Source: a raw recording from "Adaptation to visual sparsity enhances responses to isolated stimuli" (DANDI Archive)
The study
The authors image genetically targeted motion-vision neurons in the optic lobe of living, head-fixed Drosophila viewing light and dark patterns, and ask how ON (brightening) and OFF (darkening) pathway neurons adapt to stimulus sparsity, that is, whether contrast changes are rare or dense.

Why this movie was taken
It is one of many recordings, from several flies, made to measure visual responses of identified cell types; it was not chosen for what it shows. Mi1 neurons (ON-pathway medulla cells) express GRAB-ACh3.0, brighter with more extracellular acetylcholine at the cells (female, 2-7 days old; w-/+; GACh3.0/+; R19F01/+; 930 nm). One plane. Top: fluorescence. Bottom: change from each pixel's clip median (grey none, white brighter, black dimmer). First minute of 15 min; 5 raw frames averaged, about 0.38 s per frame at the stated 13 frames/s (the file also gives 3). Background subtracted; smoothed, more in the bottom panel. Bleaching is uncorrected; large alignment jumps were undone in 29 raw frames. Remaining whole-image jumps are not neural; paired black and white edges may be motion, faint stripes stray stimulus light, speckle photon noise. Stimulus identity and times, scale and orientation are unrecorded; no structures are labelled.

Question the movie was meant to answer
Does the acetylcholine signal at Mi1 neurons change during visual stimulation, and if so where and when?

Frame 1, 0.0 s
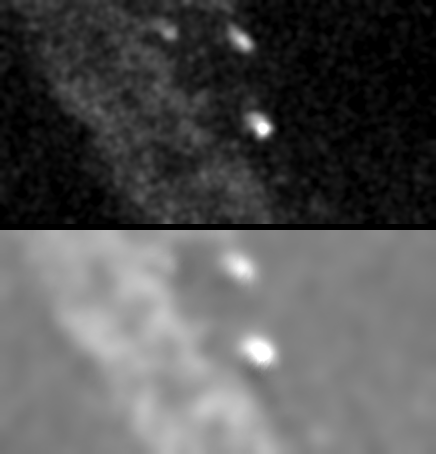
Mi1 neurons repeat once per visual column in the fly medulla, carrying brightening signals through the neuropil to the T4 motion detectors. From other work, lamina neuron L1 drives them by sign-inverting glutamate, so light reduces inhibition and depolarizes Mi1 (PMC6845231). Mi1 itself is cholinergic (PMC5435463), as is its neighbour L5, another target of L1 (PMC7034979). GRAB-ACh3.0, a muscarinic-receptor-based sensor on the Mi1 membrane, therefore reports acetylcholine outside the cell, which Mi1 or its neighbours may have released; it does not report Mi1 voltage or calcium. The experiment asks whether light and dark patterns change that acetylcholine, and whether it adapts when contrast changes are rare or dense.

The sensor-bearing processes form a dim, mottled oblique band, probably one medulla layer with arbors from many columns merged. Three compact bright profiles lie at or beyond its edge; they could be cell bodies, neurites in cross-section or another sensor-rich structure. The band and two of these profiles start above their clip medians. That could mean higher acetylcholine now, but unbleached sensor or a slightly different tissue position would look the same. The third profile barely exceeds its median, so uniform bleaching alone does not explain the pattern. One frame cannot establish a visual response.

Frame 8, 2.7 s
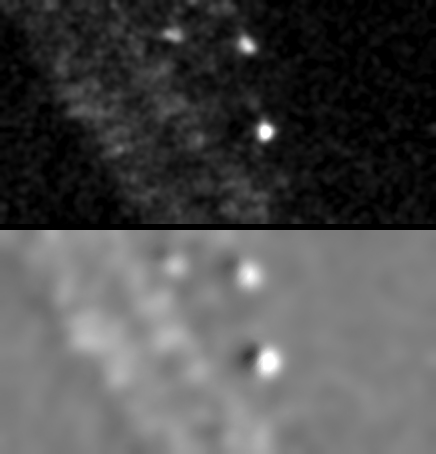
The Mi1 layer shows no brightening that would mark a new pulse of acetylcholine; its sensor signal instead drifts down over these 2.7 s. The decline is spread across the band, with uneven patches but no focus or travelling wave that would point to individual visual columns. Acetylcholine may be falling from an earlier level as acetylcholinesterase clears it and the sensor unbinds, but early bleaching or slow movement through the plane could look the same.

The three compact profiles end displaced in the same direction, each with a dark edge on the side it left, so the tissue has shifted and the dark edges are not local acetylcholine loss. Their brief dimming and sharpening mostly accompany shape changes, also suggesting movement. The third profile rose above its median just after the opening frame, so its low starting value was probably positional and is weak evidence against bleaching, contrary to my first note.

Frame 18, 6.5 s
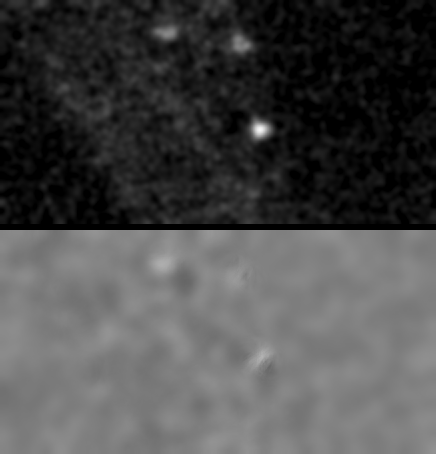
The Mi1 layer begins to pulse on top of its slow decline. Its sensor signal dips at 3.5 s, recovers modestly to a peak at 4.2 s, falls almost to the clip median by 5.0 s, then climbs to about 30% above it at 6.2 s and drops back by 6.5 s. The rises involve most of the visible layer at once, while tissue outside changes far less. Acetylcholine released together across many columns would do this, as after a change of light over much of the eye. The peaks are 2 s apart, and other flies recorded the same way also start pulsing at about 4 s, so a shared stimulus is the likely driver, although none is recorded.

The compact profiles swing back and forth, their dark edges changing sides between 2.7 and 3.5 s and again by 5.0 s, so the brain is moving too. Movement does not explain the pulses well: at 5.0 and 6.2 s the profiles lie almost in the same place, yet the layer is near its median at the first and clearly raised at the second. The slow decline underneath is probably bleaching or settling focus, since two of the profiles have dimmed as well.

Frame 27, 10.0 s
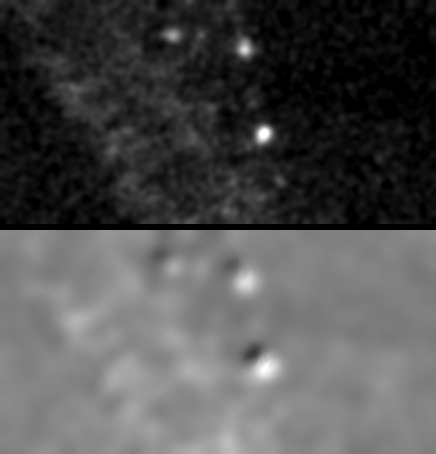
The Mi1 layer continues its rhythm with two more pulses of sensor signal. It rises from the median at 6.9 s to about 30% above it at 8.1 s, is back near the median by 8.5 to 8.8 s, then climbs through 9.6 s to a stronger peak at 10.0 s. The peaks are again about 2 s apart and involve arbors along the whole layer, so acetylcholine is probably being released across many columns by a repeated change of light. Other flies under the same recording scheme pulse with this period. Irreversible bleaching cannot make a signal rise repeatedly.

Movement is present but does not keep this rhythm. The brain jolts at 9.2 s and the brightest profile stays doubled through 9.6 s, probably two positions averaged together, yet the layer is low in the first of these views and already rising in the second. At 10.0 s the profiles sharpen and shift together, which may enlarge the apparent peak. Tissue outside the layer brightens by only a small fraction as much, so stray stimulus light can account for little of it.

The signal falls from its 8.1 s peak within about 0.4 s. Clearance and sensor unbinding in this neuropil therefore seem fast.

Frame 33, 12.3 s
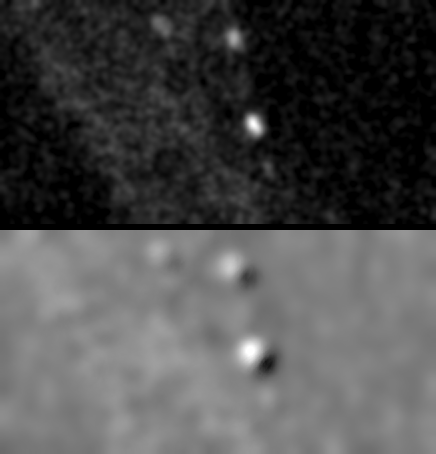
The Mi1 layer completes one pulse of sensor signal and produces another. It falls from the 10.0 s peak to near its median by 10.8 s, stays low at 11.2 s, then rises through 11.5 s to about 30% above the median at 11.9 s and is already declining at 12.3 s. This keeps the 2 s spacing of the earlier pulses and again involves the layer broadly, as expected if many columns receive the same repeated change of light and acetylcholine is cleared between repeats.

This pulse separates well from movement. The compact profiles occupy nearly the same positions at 11.2 and 11.9 s, when the layer goes from baseline to its peak. They smear at 11.5 s, a sign of another jolt, and have swung to the opposite side by 12.3 s with their dark edges reversed, but neither shift sets the time of the rise.

The brightening is patchy and the patches change from view to view. Photon noise and arbor texture probably shape them, so the response belongs to the layer as a whole and no single column can be picked out. Whether it follows brightening or darkening is unknown without stimulus times.

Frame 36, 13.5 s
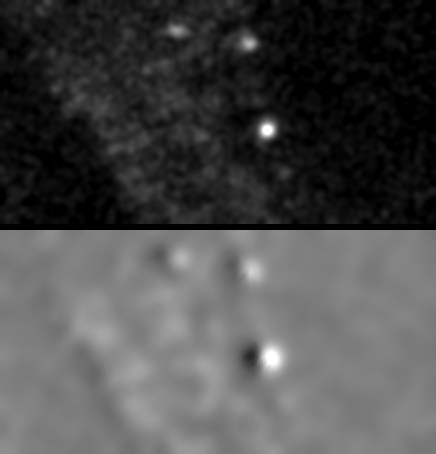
The Mi1 layer passes through the trough between two pulses of sensor signal. It drops to near its median by 12.7 s, lies slightly below it at 13.1 s, and is about 20% above it again at 13.5 s. The new rise comes roughly when the 2 s rhythm predicts, so it is probably the next release of acetylcholine across many columns rather than a chance change of focus. The compact profiles return to their usual places at 13.1 s, the position they held at 11.9 s when the layer was bright, so the trough is not set by position.

By 13.5 s the brain has moved again, and displacement does account for part of what changes. A dark strip runs along the layer's outer border, on the same side as the profiles' new dark edges, so the layer and profiles have shifted together. The coarse patches inside the layer are probably the broad rise seen through noise and moved arbor texture. Their spacing might tempt a columnar reading, but nothing here shows that individual columns respond separately.

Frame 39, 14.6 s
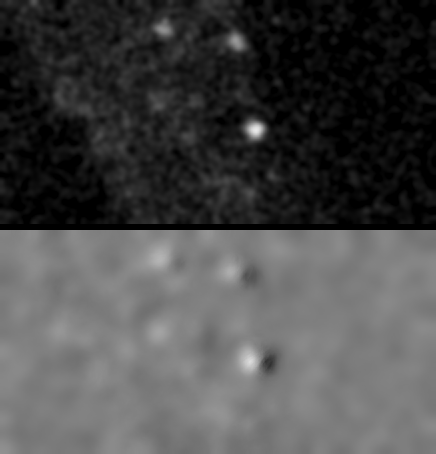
The Mi1 layer holds its raised sensor signal for one more step and then loses it. It stays 15 to 20% above its median through 13.8 and 14.2 s and returns close to the median by 14.6 s, completing another pulse in the 2 s rhythm. Its patches rearrange between 13.5 and 13.8 s although the compact profiles hardly move, which argues against a fixed group of columns and fits a broad, modest rise overlaid with photon noise. Acetylcholine released over much of the layer, then cleared before the next repeat, remains the likeliest cause.

The fall coincides with movement this time: the profiles swing across and their dark edges reverse by 14.6 s. That could exaggerate the drop, but earlier falls came at the same phase of the rhythm with different movements, so movement alone is a poor explanation.

One compact patch inside the layer stands out at 14.6 s. It could be local release or arbor texture moved into a new place, and a single appearance cannot separate them.

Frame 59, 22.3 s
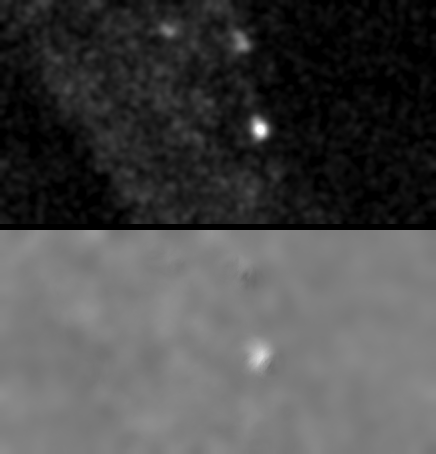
The Mi1 layer gives one last pulse of sensor signal, and then its rhythm stops. It falls below its median at 15.0 s, climbs to about 25% above it at 16.2 s and drops abruptly by 16.5 s. With this peak the pulses have kept an average spacing of 2 s since 4.2 s. Other flies recorded the same way also lose their regular pulsing at about 17 s, so a common stimulus sequence probably ended, and acetylcholine followed it across many columns.

No comparable pulse follows. The layer instead rises to a plateau 10 to 15% above its median from 17.7 to 19.2 s, strongest toward the end away from the two dimmer profiles, then sinks gradually to the median by 21.9 s. A modest, longer release under steady light could do this, but so could slow settling of depth or movement, and not every fly shows the plateau.

The compact profiles keep shifting while the layer stays flat, and the brightest one is elongated or doubled at 19.6 and 21.2 s but compact at 22.3 s. Their movement thus continues without the rhythm, which supports a visual rather than mechanical origin for the pulses.

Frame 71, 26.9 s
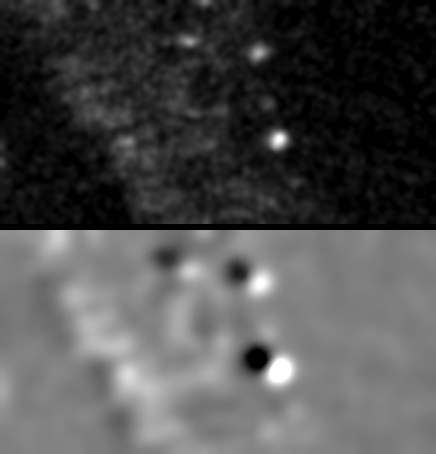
The Mi1 layer, quiet since its rhythm ended, brightens sharply at 26.9 s. It stays near its clip median through 26.2 s, gains 10 to 15% at 26.5 s only at the end beside the two dimmer profiles, and by 26.9 s is raised along most of its length, by about 40% over that end and the middle and by half as much at the far end. Arbors along the outer side gain most. A spread that starts at one end suggests acetylcholine released in neighbouring columns in turn. Medulla columns map visual space, so a bar or edge crossing the eye could produce it. Other flies recorded the same way also brighten within about a second of this time.

The brain makes its largest shift so far in the same view: all three profiles move together, leaving dark spots behind, and a dark strip marks where the layer's outer margin withdrew. Carrying a dim layer sideways should not brighten it, and the rise remains when the shift is followed. A different depth could still enlarge it and sharpen the clumps at the margin.

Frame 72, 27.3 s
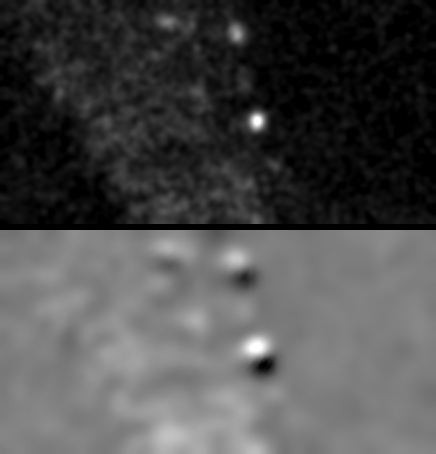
The Mi1 layer's raised sensor signal moves on along its length. Within about 0.4 s the end beside the two dimmer profiles falls nearly to its earlier level, while the far end, the least raised part at 26.9 s, becomes the brightest, about a third above baseline. The bright clumps are therefore not simply lost: the response has cleared behind and advanced ahead. Acetylcholine released column after column by a bar or edge crossing the eye explains this order well, taking roughly 0.8 s from the first rise at 26.5 s.

All three compact profiles jump back past their usual places, with their dark edges now on the opposite side, and some of that jump may be leftover alignment error. Displacement brings some new tissue into view at the far end, but the gain there remains after the shift is followed, and one shift cannot dim one end while brightening the other. Uneven tilt could do so and cannot be excluded from this passage alone.

The fast loss at the near end means acetylcholine is cleared, and the sensor releases it, within a few tenths of a second.

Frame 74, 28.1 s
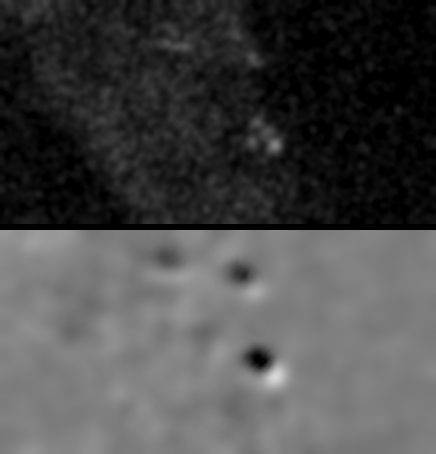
The Mi1 layer returns to rest after the travelling rise. The far end, raised at 27.3 s, has lost its elevation by 27.7 s, and the whole layer lies near its clip median at 28.1 s. The compact profiles barely move between 27.3 and 27.7 s, so this loss is not a change of sideways position. Acetylcholine falling once a moving stimulus has passed the last columns in view fits best; depth change remains possible. The brief, ordered response contrasts with the earlier pulses, which rose over much of the layer together, so the columns are probably now excited in turn rather than at once.

At 28.1 s the brightest profile breaks into several dim spots and the other two smear, probably because the averaged raw frames caught several tissue positions. Their dark centres therefore do not show acetylcholine loss. The same averaging would hide a single-column response, but should preserve a strong rise across many columns, and none is visible.

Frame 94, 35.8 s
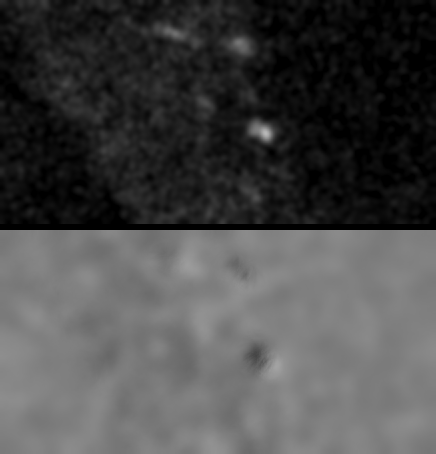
The Mi1 layer is quiet here, with no pulse and no travelling rise in its sensor signal. After movement is followed, it only drifts down slightly, by about a tenth, so no strong acetylcholine release across many columns occurs at the depth in view.

The changes that do appear come from movement. From 28.8 to 29.6 s the outer margin brightens as a continuous strip while all three compact profiles shift toward that side, leaving dark spots behind: arbors have been carried into previously dim space. The strip disappears by 30.4 s and returns weakly at intervals, as at 31.9 and 34.6 s, so it follows the shifts rather than lasting.

The tissue has also changed depth. From 28.8 s the three profiles are dimmer than before, while new spots sharpen beside the dimmest one, as expected when the plane cuts neighbouring neurites or arbors. The brightest profile often splits in two, probably because each average catches several positions. Blur and altered depth could hide a weak or single-column response, so this quiet stretch excludes only a strong one.

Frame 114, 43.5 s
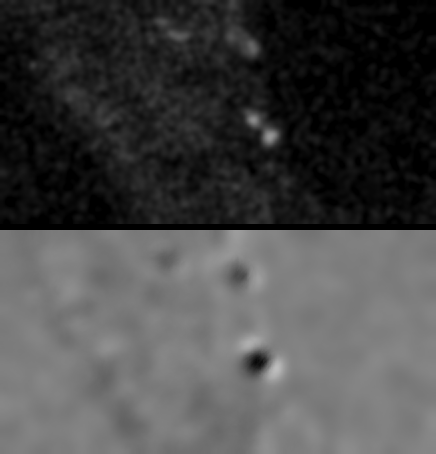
The Mi1 layer carries a second travelling rise in sensor signal, in the opposite direction to the one near 27 s. It starts at 38.5 s at the end away from the two dimmer profiles, covers the middle by 38.8 s, at more than 50% above its recent baseline, and reaches the end beside those profiles at 39.2 s as the far end fades. Acetylcholine released in neighbouring columns in turn, as a bar or edge crosses the eye the other way, would give this order. Other flies recorded the same way respond within a second or so of this time.

Sideways movement cannot produce it: the compact profiles hardly move from 38.8 to 39.6 s while the bright region advances. They do sharpen, so a return of focus may add to the overall gain, but not readily to the ordered passage. The signal is still about 30% above baseline at 39.6 s and fades gradually until about 41 s, longer than the earlier passage. Acetylcholine may linger, or depth may contribute.

The layer then stays quiet through 43.5 s, when the brightest profile splits, again suggesting averaged positions rather than acetylcholine loss at its dark centre.

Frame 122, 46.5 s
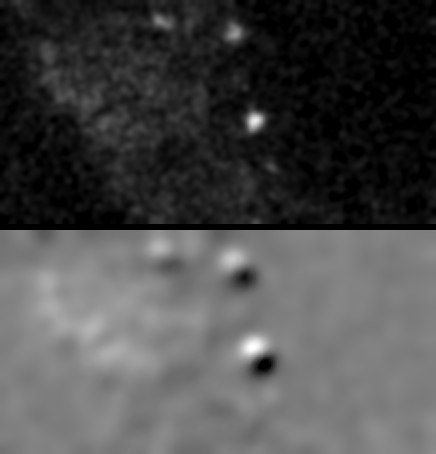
The Mi1 layer carries another travelling rise in sensor signal, again starting at the end away from the two dimmer profiles. The layer is quiet through 45.4 s, faintly raised at that end by 45.8 s, then more than 50% above its recent baseline over that end and part of the middle at 46.2 s. By 46.5 s the far end has already cleared and the rise lies over the middle and the other end, strongest along the outer side, while tissue beyond the layer barely changes.

Sideways shift explains neither step. The compact profiles lie almost where they did at 44.6 s for the first and at 43.8 and 45.0 s for the second, when the layer was much dimmer. Because medulla columns map visual space, a bar or edge crossing the eye would release acetylcholine in this order, and it is the same direction as the passage near 39 s. Other flies recorded the same way respond near this time as well. Stimulus times are not recorded, so the cause is inferred, but uneven depth change or tilt is now the less likely reading.

The far end clears in about 0.4 s, so release there is brief.

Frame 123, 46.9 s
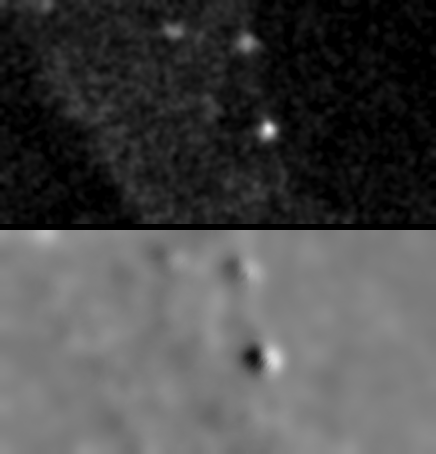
The Mi1 layer clears its travelling rise, returning to within about 10% of its baseline along its whole length. The outer-side elevation of 46.5 s goes within about 0.4 s, much as the far end cleared one step earlier, so brief acetylcholine release followed by fast clearance fits both losses. All three compact profiles jump together and their dark edges change sides, but displacement alone would carry a raised patch along with the arbors rather than remove it.

A bright structure appears at the field's edge, where the layer continues past the end beside the two dimmer profiles. It lies farther along the same path, so it is probably the next arbors to be reached as the stimulus passes on. Tissue carried in by the shift could look the same, and its position at the edge of view makes that hard to judge.

A faint interior patch moves by roughly the same amount as the profiles, suggesting fixed neurite or arbor texture rather than release.

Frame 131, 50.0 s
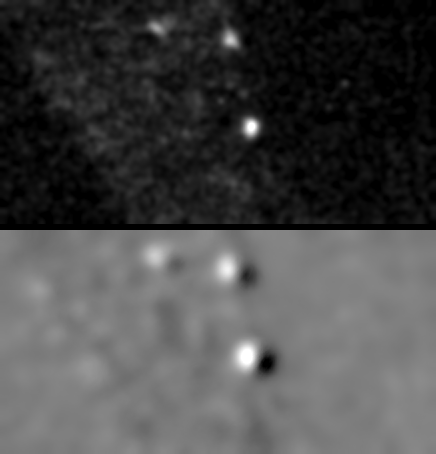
The Mi1 layer shows no acetylcholine response here, while its tissue drifts from one displaced position to the other. The compact profiles cross their usual places around 48.1 s, step back slightly at 48.5 s, then move on toward the layer's outer side, where dark spots mark the places they left. The layer stays near its clip median through this mostly gradual passage. Movement as large as that during the travelling rises therefore leaves the layer flat, which strengthens the case that those rises were acetylcholine.

The structure at the field's edge has gone by 47.3 s although the profiles have barely moved since 46.9 s. A brief response at the tip of the layer, the last part in view to be reached, fits that better than another profile carried in by a shift; a depth change could also do it.

By 50.0 s all three profiles are brighter and sharper than at 48.1 s. A shared change of focus or less motion blur probably explains this. Faint patches along the outer margin fit arbors carried outward.

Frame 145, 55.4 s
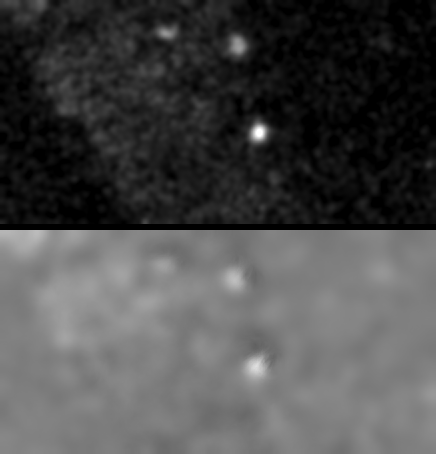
The Mi1 layer starts a new response at the end beside the two dimmer profiles. After a quiet stretch through 54.6 s, the tip of the layer at the field's edge brightens faintly at 55.0 s, and by 55.4 s that end is about 60% above its recent baseline and the adjoining part about 35%, while the middle and far end have hardly changed. Acetylcholine released by Mi1 or its cholinergic partners in one group of neighbouring columns would produce such a regional rise, as when a bar or edge enters the part of visual space they see.

Movement is a poor explanation. The compact profiles lie almost exactly where they did at 54.6 s and close to their 50.8 s places, when the same arbors were dim, and they do not brighten with the layer. The bright patch at the field's edge appears in the same place as at 46.9 s and without a jump, so it is probably the continuation of the layer responding with its neighbours rather than an alignment error. Faint patches outside the layer and possible tilt limit confidence in any one view.

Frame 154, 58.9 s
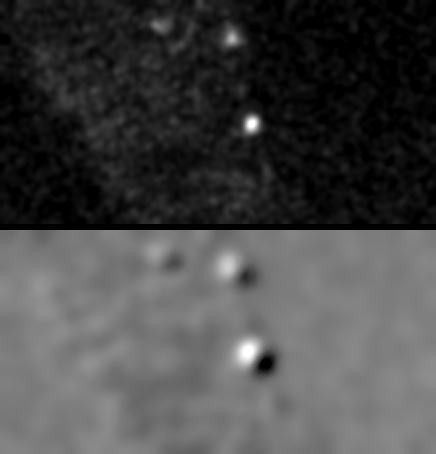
The Mi1 layer's response travels from the end beside the two dimmer profiles to the other end. The rise that began at 55.4 s spreads by 55.8 s, when the middle and far end are 40 to 60% above baseline and the starting end is fading. At 56.2 s only the far end is still raised, by about 30%, and by 56.5 s the layer is quiet. This is the same direction as the passage near 27 s and opposite to those near 39 and 46 s. An acetylcholine signal crossing many columns in under a second, in alternating directions, is what bars or edges swept across the eye would produce.

The compact profiles move little between 55.4 and 55.8 s, so sideways shift does not carry the bright region along. They swing at 56.2 and 56.9 s and again afterwards without any matching rise, and at 58.5 and 58.9 s they sit displaced outward while the layer remains slightly below its median.

Over this minute the layer has pulsed as a whole about every 2 s and later responded in four brief passages. Stimulus times are missing, so brightening and darkening responses cannot be separated.

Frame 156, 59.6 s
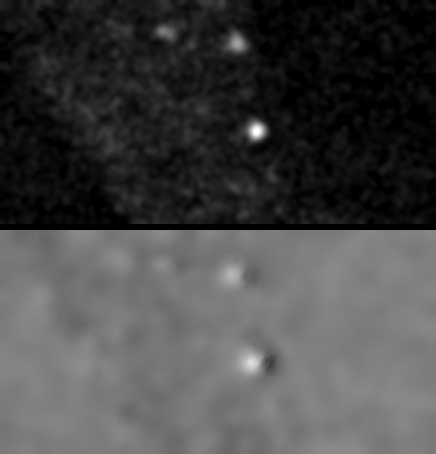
The Mi1 layer ends the minute at rest, slightly below its clip median, with no pulse or travelling rise that would mark acetylcholine release. The small deficit is spread along the layer at 59.2 and 59.6 s. It probably reflects slow bleaching and drift, because the clip median was set partly by the brighter early part of the recording.

By 59.6 s all three compact profiles have slid partway back toward their usual places. Their raised signals and dark edges shrink together, as expected if displacement rather than acetylcholine produces these pairs. The brightest profile, elongated at 59.2 s, is round again, suggesting less movement within that average.

A faint patch beside the dimmest profile at 59.6 s does not match the position of a similar one at 59.2 s, even allowing for the profiles' movement. Shifting mottling is the likelier cause, and no single responding column is identified.

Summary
Mi1 neurons repeat in each medulla column and carry brightening signals to T4. From other work, light relieves L1's glutamatergic inhibition, depolarizing Mi1, which releases acetylcholine. GRAB-ACh3.0 on Mi1 membranes reports acetylcholine outside the cell, from Mi1 or cholinergic neighbours.

The sensor-bearing layer starts well above its median at 0.0 s and declines, probably through bleaching, settling depth or an early response. From 4.2 to 16.2 s it pulses as a whole about every 2 s, with well-formed peaks about 30% above the median at 6.2, 8.1, 10.0 and 11.9 s. The rhythm then stops. Four brief rises follow, each passing along the layer in about a second: near 26.5–27.3 and 55.4–56.2 s away from the end beside the two dimmer profiles, and near 38.5–39.2 and 45.8–46.5 s toward it. The brain moves throughout, and paired bright and dark edges on the three compact profiles show this, as at 13.5 and 46.9 s. But the profiles hold nearly the same position from baseline to peak at 11.2–11.9 s and while the rise advances at 38.8–39.2 s. No single column could be isolated.

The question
Yes, very probably: the acetylcholine signal at Mi1 neurons changes during visual stimulation. It rises across the whole visible layer in a 2 s rhythm between 4 and 17 s, and later in four passages that cross the layer in alternating directions. The rises remain after tissue movement is followed, and are far weaker or absent outside the layer. Three of four other flies recorded the same way pulse with the same period, and all four respond near 27, 38, 46 and 56 s. Repeated changes of light over much of the eye, then moving bars or edges, would explain this, since columns map visual space. Stimulus identity and times are unrecorded, so the link is inferred and brightening cannot be told from darkening. Some stray light may add to the rhythmic pulses, and depth changes may alter the size of the 26.9 and 38.8 s rises. The minute cannot show adaptation.

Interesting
1. The layer's early fall (0–6.5 s) is steeper than its later trend, and other flies show a similar start. Acetylcholine might start high, perhaps because scan onset excites the visual system, then adapt. My confidence is low; bleaching or settling tissue may suffice. Restarting scans after dark pauses, with an acetylcholine-insensitive sensor as control, would separate these.

2. Three compact profiles far outshine the layer but do not follow its travelling rises. They could be Mi1 cell bodies or neurites away from release sites, or sensor accumulations. That they are fixed structures is fairly certain; their identity is not. A z-stack with a Mi1 membrane marker would identify them, and applied acetylcholine with a muscarinic blocker would show whether their sensor responds.

3. Most responses clear in about 0.4 s, yet the rise at 39.2 s fades until about 41 s. The stimulus may differ, acetylcholine may linger, or returning focus may contribute. That the slow fade occurs is fairly certain; its cause is a guess. Repeating known bars in both directions, with a second inert fluorophore and an acetylcholinesterase blocker, would separate clearance from depth.

